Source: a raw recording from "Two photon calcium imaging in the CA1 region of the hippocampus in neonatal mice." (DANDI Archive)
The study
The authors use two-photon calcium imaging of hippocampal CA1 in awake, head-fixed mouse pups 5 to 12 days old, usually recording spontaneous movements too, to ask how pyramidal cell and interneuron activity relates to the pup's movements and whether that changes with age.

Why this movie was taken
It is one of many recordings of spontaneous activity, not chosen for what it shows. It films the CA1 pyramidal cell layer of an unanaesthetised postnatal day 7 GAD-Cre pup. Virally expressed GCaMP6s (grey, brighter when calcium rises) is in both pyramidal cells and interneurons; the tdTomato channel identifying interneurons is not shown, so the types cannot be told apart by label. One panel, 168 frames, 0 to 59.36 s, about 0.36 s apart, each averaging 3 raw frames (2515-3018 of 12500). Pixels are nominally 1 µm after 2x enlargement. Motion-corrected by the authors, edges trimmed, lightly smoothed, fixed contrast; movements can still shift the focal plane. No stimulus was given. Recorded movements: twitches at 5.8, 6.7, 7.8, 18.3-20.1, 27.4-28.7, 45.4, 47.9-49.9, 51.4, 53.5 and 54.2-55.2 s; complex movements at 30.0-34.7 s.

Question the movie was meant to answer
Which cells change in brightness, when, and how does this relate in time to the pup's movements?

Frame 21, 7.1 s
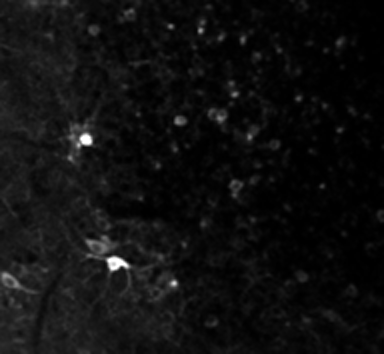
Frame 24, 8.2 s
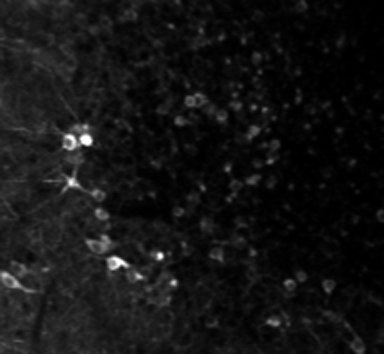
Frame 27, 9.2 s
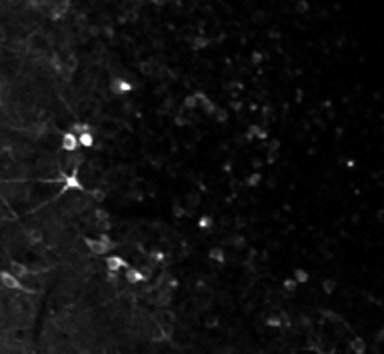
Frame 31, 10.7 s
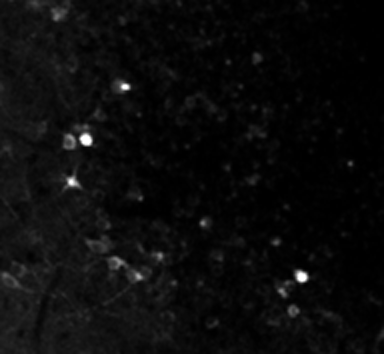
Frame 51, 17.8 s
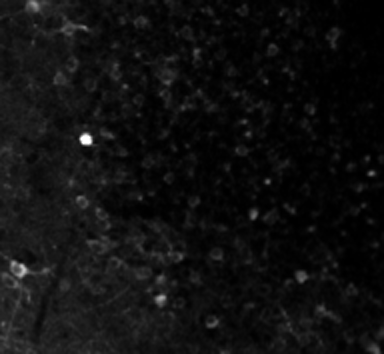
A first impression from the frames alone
CA1 recruits widely about one to two seconds before recorded twitches after stillness. Seen: the population builds from 3.6 s to 5.7 s, before the 5.8 s twitch, and many somata and the neuropil brighten from 17.1 s, before the 18.3 s bout. Smaller rises precede 27.4 s and 45.4 s. Known: at this age the usual account is twitch, then sensory feedback, then CA1. Inference: a slow brain-state change or shared upstream drive may set the moment for both CA1 activity and movement, or small movements went undetected. A motor-command copy would be expected to lead by far less. One minute contains few bouts, so chance is not excluded.

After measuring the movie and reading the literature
Newborn hippocampus sometimes lights up before a twitch
In a week-old mouse pup, many hippocampal cells began to brighten one to two seconds before two of four recorded movements that followed quiet, but across five one-minute clips this happened before only 7 of 20 such movements, and chance is not excluded.

The needed test, the full 12,500-frame recordings with EMG, could not be run, and one-minute clips do not exclude chance. What follows is narrower than the first reader's title.

In week-old pups the hippocampus usually follows the body: a limb twitches, sensation returns, CA1 responds. The reader noticed the opposite order, and the pixels agree for two of the four movements that follow stillness in this clip. Before the 5.8 s twitch fluorescence on the left rises from 0.035 to 0.055 between 3.2 and 5.7 s; before the 18.3 s bout it rises from 0.046 to 0.067 between 16.7 and 17.8 s. Somata, process-bearing cells and neuropil take part. At 27.4 and 45.4 s there is only a shallow ramp, and the burst starts with the twitch.

This is not a timing or motion error. Residual image motion rises at recorded movement times and stays at baseline when the early bursts start. Averaging three frames blurs time by about 0.36 s, and the indicator can only delay. Excerpting one chosen minute could make it look more regular than it is.

Across five clips (four pups), a burst starts 1-2.5 s before 7 of 20 first movements, and not before the other 13. In the four other clips 11 bursts have no recorded movement within 2.5 s. Of 20 bursts starting in quiet time, 9 precede a movement where 5.8 were expected (p=0.08); other thresholds give p=0.05-0.22. Fluorescence slope before first movements exceeds shuffles (p=0.002; without the main clip p=0.019), and so do single-cell onsets (p=0.034; without main p=0.058). The fraction of rising tiles does not (p=0.36), and nothing remains when the main clip and rec_15974707 are both removed (p=0.29-0.87). These values are uncorrected.

My best account is the plain one (about 55%): recurring bursts, partly independent of movement, plus a feedback response when the pup moves. A slow change of state driving both is the interesting rival (about 25%). Missed small movements are possible (about 16%), because 5 of 39 recorded movements also left no image shift. None of these causes was tested.

The nearest paper is the source itself. Its Discussion says that at P12 active cells increase about 1 s before movement, too early for a motor-command copy, and suggests arousal or neuromodulation. It does not say so for P7 in what I read. Its Figure 2A should plot the P7 interval, but I could not see it. What is left as new is a hint: some bursts precede first movements after stillness before the P9 switch.

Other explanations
1. Slow arousal/neuromodulatory change or shared upstream drive acting on both CA1 and movement, about 25%. For: seconds-long build-up, widespread recruitment, two events in another pup, slope and cell tests. Against: 13 of 20 first movements lack such a burst, 11 bursts lead nowhere, tile test null. No EMG or state record: untested.
2. Small unscored movements (face, whiskers, tail) with ordinary feedback, about 16%. For: scoring was manual from limb piezos or side cameras; recorded movements at 45.4 and 47.9 s left no image shift, so small ones can be invisible (5 of 39 missed); one unrecorded burst (rec_15974734, 32 s) carries a shift. Against: no image shift at the early burst onsets (main 4.3, 16.7 s; rec_15974707 5.6, 17.6 s). Untestable without EMG or video.
3. Clock offset or annotation 1-2 s late, under 2%: image motion starts at recorded times.
4. Focus shift, motion or display artefact, under 2%: shift at baseline; different somata light at different times.
5. Motor-command copy, under 2%: expected lead is far shorter.

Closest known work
PMC9363116 (opened; source paper) is the nearest: same preparation, about 1 s CA1 build-up before movement, same argument against a motor copy and same suggested mechanisms. Differs: P12, small average increase. Left as new: only that broad bursts precede some (7 of 20) first movements after stillness at P7-8, at chance-compatible frequency. PMC10217913 (opened, passages): neonatal rat early sharp waves evoked by somatosensory stimulation on a tens-of-ms scale; supports movement then hippocampus; no seconds-long lead in passages read. PMC9762703 (opened, movement passages): CA1 network bursts P3-18, many under nitrous oxide; no pre-movement lead in passages read. PMC11489827 (opened by keyword only): no match for movement words. PMC6281370 (abstract only): corollary discharge in infant rat precerebellar nuclei peaks sharply at twitch onset. PMC11082381 (abstract only): entorhinal activation precedes early sharp waves. Karlsson 2006, Valeeva 2019, Mohns and Blumberg 2010 and Vinck 2015 known only as cited; not opened.

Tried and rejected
Needed tests that could not be run: full 12,500-frame recordings and more pups, EMG or video for small movements, tdTomato for cell type. Clock offset: rejected. Focus/motion artefact: rejected for early rises. Chance: NOT rejected. Results against a real lead: tile fraction (p=0.25-0.36), single-cell onsets in the main movie alone (p=0.23), burst counts at three thresholds (p=0.05-0.22), no excess without main and rec_15974707 (p=0.29-0.87), no pre-movement excess in rec_15974682, rec_15974734, rec_15974726 tested singly (p=0.32-0.56). 'All movements' instead of first after stillness: slope p=0.047 all five, p=0.24 without main. >=5 s stillness, the reader's own criterion, run in a check: 19 movements, same picture. One literature search refused because the allowance was used.

